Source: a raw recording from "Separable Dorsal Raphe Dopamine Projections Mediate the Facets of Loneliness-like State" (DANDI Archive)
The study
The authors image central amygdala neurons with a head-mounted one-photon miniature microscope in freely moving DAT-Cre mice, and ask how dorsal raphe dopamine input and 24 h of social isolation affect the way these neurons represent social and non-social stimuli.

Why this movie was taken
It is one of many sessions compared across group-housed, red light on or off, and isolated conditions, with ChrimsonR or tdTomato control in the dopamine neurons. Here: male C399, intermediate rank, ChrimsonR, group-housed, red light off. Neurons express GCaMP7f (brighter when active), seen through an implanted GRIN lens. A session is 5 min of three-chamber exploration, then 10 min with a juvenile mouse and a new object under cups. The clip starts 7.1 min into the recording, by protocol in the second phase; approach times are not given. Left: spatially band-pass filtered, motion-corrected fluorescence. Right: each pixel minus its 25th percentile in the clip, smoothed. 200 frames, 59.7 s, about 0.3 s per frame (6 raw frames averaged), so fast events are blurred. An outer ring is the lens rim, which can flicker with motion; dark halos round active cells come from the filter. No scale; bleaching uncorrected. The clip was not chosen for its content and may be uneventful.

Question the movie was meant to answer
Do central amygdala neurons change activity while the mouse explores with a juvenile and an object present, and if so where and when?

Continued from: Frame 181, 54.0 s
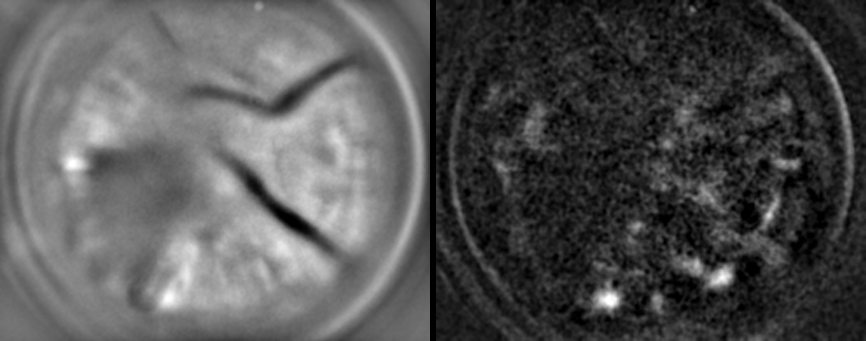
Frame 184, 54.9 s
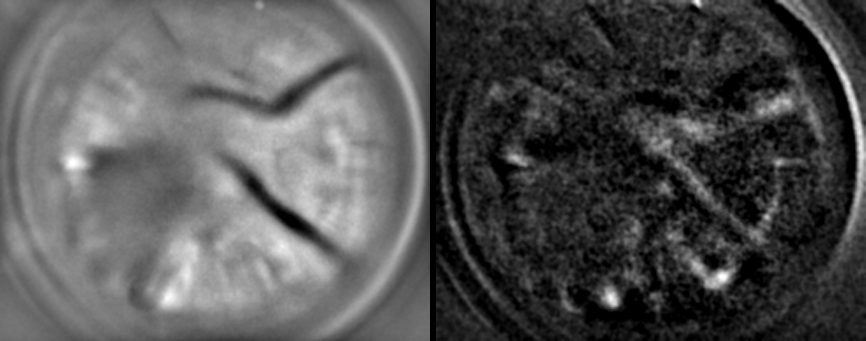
The brain probably shifts strongly against the lens from 54.3 s, so little of the new signal by 54.9 s can be read as firing. The rim brightens with a dark band inside it, while the steady bright body gains a sharp streak beside a dark patch. The large vessels brighten mainly along the edges facing each other, and the branched vessel also darkens on its far side. Uneven tissue movement or a focus change fits this better than neurons switching on together. The patch below the branched vessel's outer end was faintly present at 54.0 s but stretches along the vessel as the shift grows, so activity there is doubtful.

One likely exception is the neuron near the lower vessel's inner end that fired at 4.8 and 45.6 s. A compact spot returns to its place, peaking at 54.3 s before being overlapped by the vessel edge, so a third burst is probable.

The lower-rim neurons probably remain active. The brighter one of the pair keeps its contrast from 54.0 to 54.9 s, although its outline changes. The neuron below the outer part of the lower vessel dips at 54.6 s and partly recovers by 54.9 s, beside new dark flanks, so movement explains the dip better than calcium clearance.

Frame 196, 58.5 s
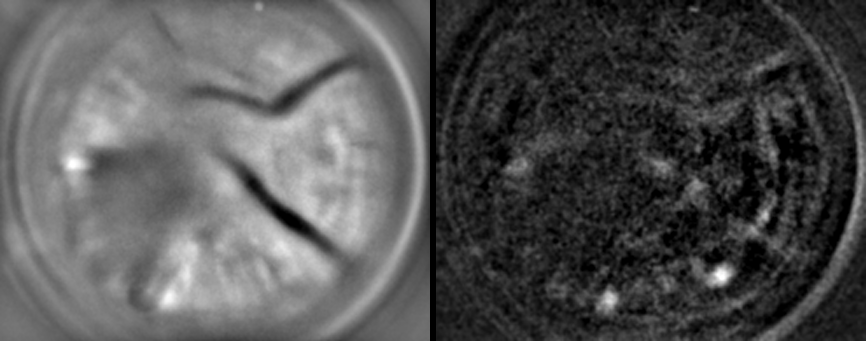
Two neurons near the lower rim keep their calcium raised for several seconds, so sustained or repeated firing fits better than a single brief burst. The brighter cell of the pair dims modestly by 57.3 s but remains compact at 58.5 s. The neuron below the outer part of the lower vessel stays bright throughout, while its weaker neighbour fades by 58.5 s. These spots hold their places as the lower vessel's edges go from bright to dark and back to near baseline, which argues against displacement as the main cause. Their overlap could reflect shared input, but is not evidence of it.

The patch at the branched vessel's outer end outlasts the shift: it stays bright when the rim is weak at 55.2 and 55.8 s, then fades over the next two to three seconds. Slow or out-of-focus neuronal activity is therefore more plausible there than it seemed, although bands parallel to the rim replace it by 58.5 s. The short streak beside the lower vessel's outer end survives the vessel reversals, so activity there remains possible, though those bands now flank it. Two soft spots near the lower vessel's inner end at 58.5 s, one faintly present at 57.9 s, are only tentative bursts.

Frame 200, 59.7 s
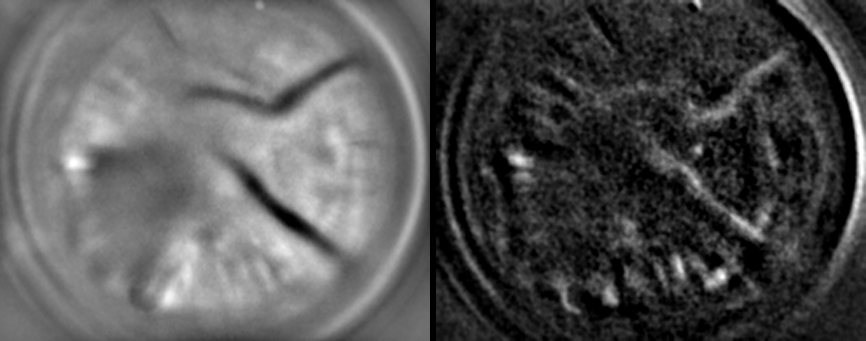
The neuron below the lower vessel probably fires a fourth burst while the brain shifts. Its elongated spot, between the two active lower-rim neurons, emerges at 58.8 s, peaks at 59.1 to 59.4 s and is dimming by 59.7 s. It has the exact place and tilt of the cell that fired at 0.9, 20.4 and 29.1 s. Stronger shifts at 3.9 and 51.0 s produced only thin parallel streaks in this tissue and no bright spot there, so displacement alone explains it poorly, though similar weak streaks flank it now.

The shift itself begins at 58.8 s and lasts to the end. The rim brightens with a dark band inside it, streaks return beside the steady bright body, and the large vessels brighten along the edges facing each other, much as at 54.9 s. That repeated pattern suits the same tissue movement or focus change better than altered blood volume.

The two lower-rim neurons probably still hold raised calcium. One keeps its contrast and the other dips by about a quarter as the shift begins, so clearance cannot be judged. Both soft spots near the lower vessel's inner end vanish by 58.8 s, leaving those bursts unconfirmed. A compact spot between the vessels, faint at 59.4 s and clearer at 59.7 s, lies where a neuron fired around 10 and 46 s; that cell may be starting to fire again.

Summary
Central amygdala neurons are mostly GABAergic and inhibit one another and downstream targets. When one fires, calcium enters and GCaMP7f brightens, then fades as calcium is cleared. With the red light off, this activity arose without driving the dopamine axons.

Over the minute, activity was mostly sparse, and a small set of neurons probably fired repeatedly, each in its own fixed place. A cell below the lower vessel fired near 1.2, 20.7, 29.4 and 59.1 s; one between the large vessels near 3.0, 33.6 and 44.4 s; its neighbours near 4.5 and 42.3 s, near 4.8, 45.6 and 54.3 s, and near 10 and 46 s; one by the lower lens rim near 11, 38 and 52 s; and one against the lower vessel near 12, 26, 39 and 46 s. Most rose within one or two averaged frames and decayed over about 1 to 2.5 s; the lower-rim cell took about 4 s. The neuron beside that vessel's outer end differed, rising slowly from about 15 s, peaking near 20 s and declining to little by 38.7 s. A broad glow between the vessels peaked near 24.6 s; slow population activity or displacement could explain it. From 51.6 to 58.5 s, several lower-rim neurons had overlapping calcium rises. Repeated brain shifts, strongest near 3.9, 51.0 and 59.7 s, obscured other firing.

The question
Yes for activity, no for its cause. Individual neurons probably do change activity during the juvenile-and-object phase, mainly between the large vessels, beside and below the lower vessel, and along the lower rim. The best evidence is that compact spots return to nearly the same place, rise fast and decay, while stronger tissue shifts at other times leave those places dark. The spot against the lower vessel is less secure in shape, because the vessel often darkens when it flares. Without approach times, no transient can be assigned to the juvenile, the object or locomotion, and one session cannot test dopamine input or isolation.

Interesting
1. Neurons differ in how long calcium stays raised: seconds in most, but about 12 s above half its peak in the outer-end neuron, with a rise of some 5 s. Sustained firing could track a behavioural state while bursts mark brief events; slow focus drift is the main rival. Moderate confidence in the difference, low in its meaning. Extract traces, align them with behaviour video, and record spikes from such cells.

2. Cells near one another sometimes fire within about a second: two between the vessels at 4.5 to 4.8 s, several there and beside the lower vessel at 45 to 46 s, and the lower-rim group from 51.6 s. They do not always do so: the cell that fired at 33.6 s did so without those neighbours. Shared input is possible, but one-photon recordings carry large background fluctuations and spatial overlap [PMC5871355]. Low to moderate confidence. Compare their correlation with shuffled data across sessions, and use two-photon imaging to separate cells.

3. The large vessels sometimes darken or lighten when the rim does not follow (6.6–8.1 s, 40.5–41.4 s, 47.4 s). Blood volume might follow arousal or local activity, but focus change is equally plausible. Low confidence. Image an activity-independent fluorophore or haemoglobin absorption alongside head acceleration.

